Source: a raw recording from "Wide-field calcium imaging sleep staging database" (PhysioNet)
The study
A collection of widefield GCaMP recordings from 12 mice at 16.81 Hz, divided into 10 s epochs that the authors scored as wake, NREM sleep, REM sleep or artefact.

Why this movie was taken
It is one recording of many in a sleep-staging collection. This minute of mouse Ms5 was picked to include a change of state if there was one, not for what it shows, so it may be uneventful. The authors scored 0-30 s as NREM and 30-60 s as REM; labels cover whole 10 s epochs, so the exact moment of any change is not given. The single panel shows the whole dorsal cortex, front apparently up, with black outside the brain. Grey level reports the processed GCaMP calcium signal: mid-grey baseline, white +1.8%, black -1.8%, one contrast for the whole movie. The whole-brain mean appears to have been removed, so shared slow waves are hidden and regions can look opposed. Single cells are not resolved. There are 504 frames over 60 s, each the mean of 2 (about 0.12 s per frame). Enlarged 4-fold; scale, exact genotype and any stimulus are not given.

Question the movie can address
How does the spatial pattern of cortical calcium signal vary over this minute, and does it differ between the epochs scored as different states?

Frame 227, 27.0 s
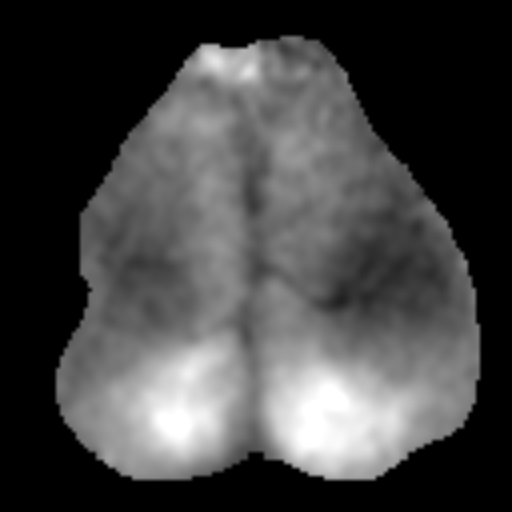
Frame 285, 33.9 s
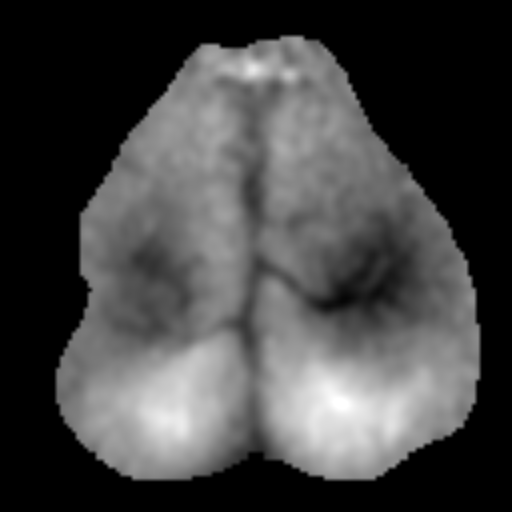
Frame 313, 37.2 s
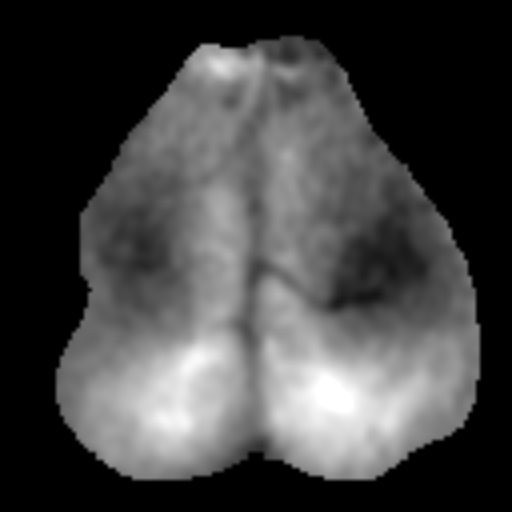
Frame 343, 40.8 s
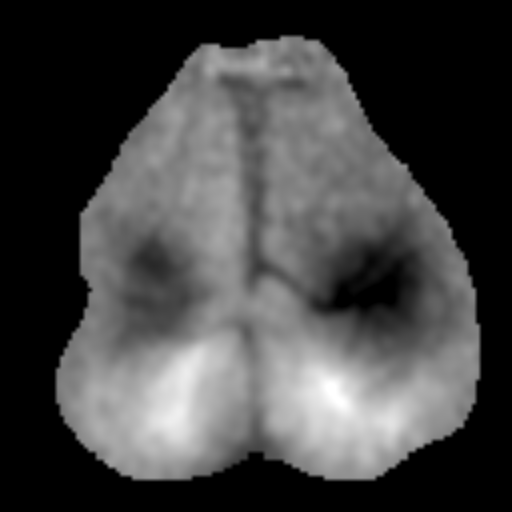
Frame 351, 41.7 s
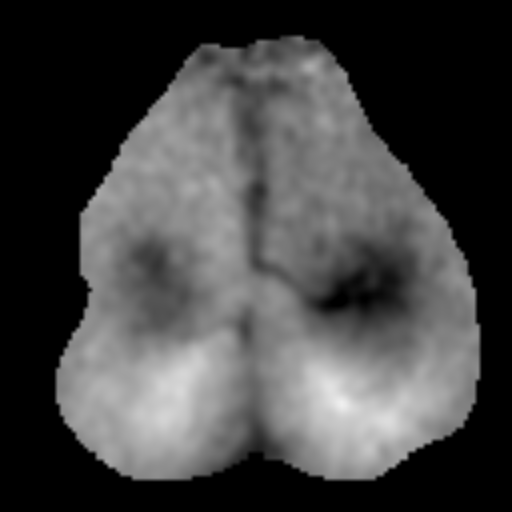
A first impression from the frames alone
The posterior of two visual subpeaks drops out about 33 s, so the forward shift of visual activity begins just after REM scoring starts. Frames: at 27.0-27.3 s visual cortex in this hemisphere has two separate maxima, a posteromedial one (probably primary visual) and an oblique one in front and lateral. At 29.0 s the posteromedial one is large, and at 32.4 s both are present. From 33.9 s through 37.2 and 40.8 s only the oblique anterior ridge stands out. The opposite visual cortex changes from a posterior spot to an elongated oblique ridge by 39-41 s. My notes dated the forward shift to about 46 s, so its first step was probably missed. Regional weighting inside visual cortex changes even though the coarse occipital pattern carries across the boundary, so this is a better candidate state difference than overall posterior dominance. Inference: REM-type input may favour higher visual or posterior parietal areas over primary visual cortex. A growing blood shadow from the transverse sinus over the posterior pole is the main alternative. At 30.8 s the anterior subpeak is briefly ahead, so the change may fluctuate rather than step.

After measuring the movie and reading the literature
Back visual cortex fades gradually around REM onset
In one sleeping mouse the rearmost, innermost part of the visual signal fades about 33 s into the movie, but similar fades occur well inside a single sleep state in this and most other movies opened, so it is not shown to be a switch caused by REM sleep, and blood volume could be responsible.

The tests that would settle this (reflectance, retinotopy, EEG timing, many transitions) cannot be run on these files, so cause and areal identity are untested.

During NREM sleep this mouse builds a strong occipital signal that outlasts the scored NREM-REM boundary at 30 s. The first reader saw the rearmost of two visual subpeaks vanish at about 33 s and proposed that REM favours higher over primary visual cortex.

The fade is real on the image right. The posteromedial maximum disappears from 32 s, its signal falling from 1.78% to 1.15% while the anterior peak stays near ceiling. The loss is bilateral and medially weighted, spares the midline and is not motion. It persists in unclipped pixels, and a common per-frame mean cancels in the posterior-minus-anterior difference. But much of the right peaks is clipped before 33 s, which makes the change look more sudden. On the left, both parts fall together and the posterior peak leads until about 41 s.

The unclipped right difference drifts over the minute: 0.23, 0.29, 0.21 in NREM, then -0.09, -0.24, -0.66 in REM. A fall inside NREM at 22.5 s is as large over 4 s (-0.39 versus -0.33) with a similar map (r = 0.78), and falls recur in REM at 46 and 54.5 s. Against this reading, the NREM fall is transient: over 6-8 s it is smaller (-0.26, -0.20) than the one at 33 s (-0.39, -0.35), and smaller by projection.

Across movies, a boundary fall appears in 2 of 2 NREM-REM recordings, both from this mouse, the other starting before scored REM. Yet single-state falls of at least 0.33 over 4 s occur in 5 of 6 movies, and of at least 0.35 over 8 s in 4 of 6. All REM epochs lie below all NREM epochs in both transition movies, so a modest REM-related component is possible, but two drifting records from one mouse cannot establish it.

Occipital dominance in REM and its build-up beforehand are published (PMC9653484). Blood volume rises first in retrosplenial and posterior cortex at REM entry (PMC13408869), which would darken this region if correction is incomplete; this is inference. The subpeaks are about 9 pixels apart and may share one area. What remains new is a small, unproven refinement of a known occipital pattern. The record has no paper text.

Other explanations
1. Residual blood volume (about 45%). For: slow and posteromedial; PMC13408869 reports blood volume rising first in retrosplenial/posterior cortex at the NREM-REM transition, about 15 s before anterior cortex; PMC7758068 reports arteriole dilation into REM. Against: smooth change, midline sinus barely changes (-1.06 to -1.16), and correction for hemoglobin may already have been done (unknown). Untested.

2. Shadow of the transverse sinus over the pole (about 10% as main cause). Against: the loss peaks at row 111 and is smaller at row 117 and on the midline.

3. REM reweighting from primary to higher visual cortex (about 7%). For: lower P-A in REM in two Ms5 movies, sustained fall at 33 s. Against: single-state falls of similar size; the two other REM recordings, Ms5_fc6 and Ms6_fc2, do not hold a steady low value in REM; subpeaks are about 9 px apart without retinotopy and may share one area.

4. Display clipping. It hides earlier drift between peaks but does not create the fall: unclipped pixels fall too.

5. Mean removal. Subtracting one common value per frame cancels in P-A, so it cannot create the change; pixelwise regression of the mean, if that was used, could contribute and is untested.

6. Motion. Excluded for 5-45 s.

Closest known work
Nearest: PMC9653484 (passages read), cortex-wide calcium imaging in mice. Visual and retrosplenial activity is high in REM; REM-like occipital states occur in NREM and increase in the 20 s before REM. Same: occipital dominance crossing the boundary and fluctuating in NREM. Different: region-level; no split within visual cortex found in the passages read.

PMC13408869 (passages read): at REM entry blood volume rises first in retrosplenial/posterior cortex and spreads forward over about 15 s. Same: timescale and place, in the direction that would darken fluorescence. Different: blood volume, not GCaMP.

PMC7758068 (passages read): arterioles dilate from about 20% to about 40% from NREM into REM; somatosensory cortex.

PMC13181125 (abstract only): anterior and posterior retrosplenial cortex differ functionally; not about sleep.

Left as new: only an unproven finer-scale fade within the known occipital pattern.

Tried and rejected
- Frame repetition: no repeated consecutive frames.
- Rigid motion: under 0.1 px in the finding's window.
- Rpost-Rant as a timing measure: rejected, both ROIs clip before 33 s; replaced by unclipped pixels.
- Sinus shadow as sole cause: rejected on the spatial profile.
- Projection on the 33-s map: its cosine of 0.98 at 32.5 s is circular and was not used. Steps at 41.5 s (0.203) and 54.5 s (0.218) match the one at 32.5 s (0.200); the 23-s NREM step is smaller (0.088).
- My first draft called the NREM fall equal to the 33-s fall; longer windows show that holds only at 4 s, so that statement was narrowed.

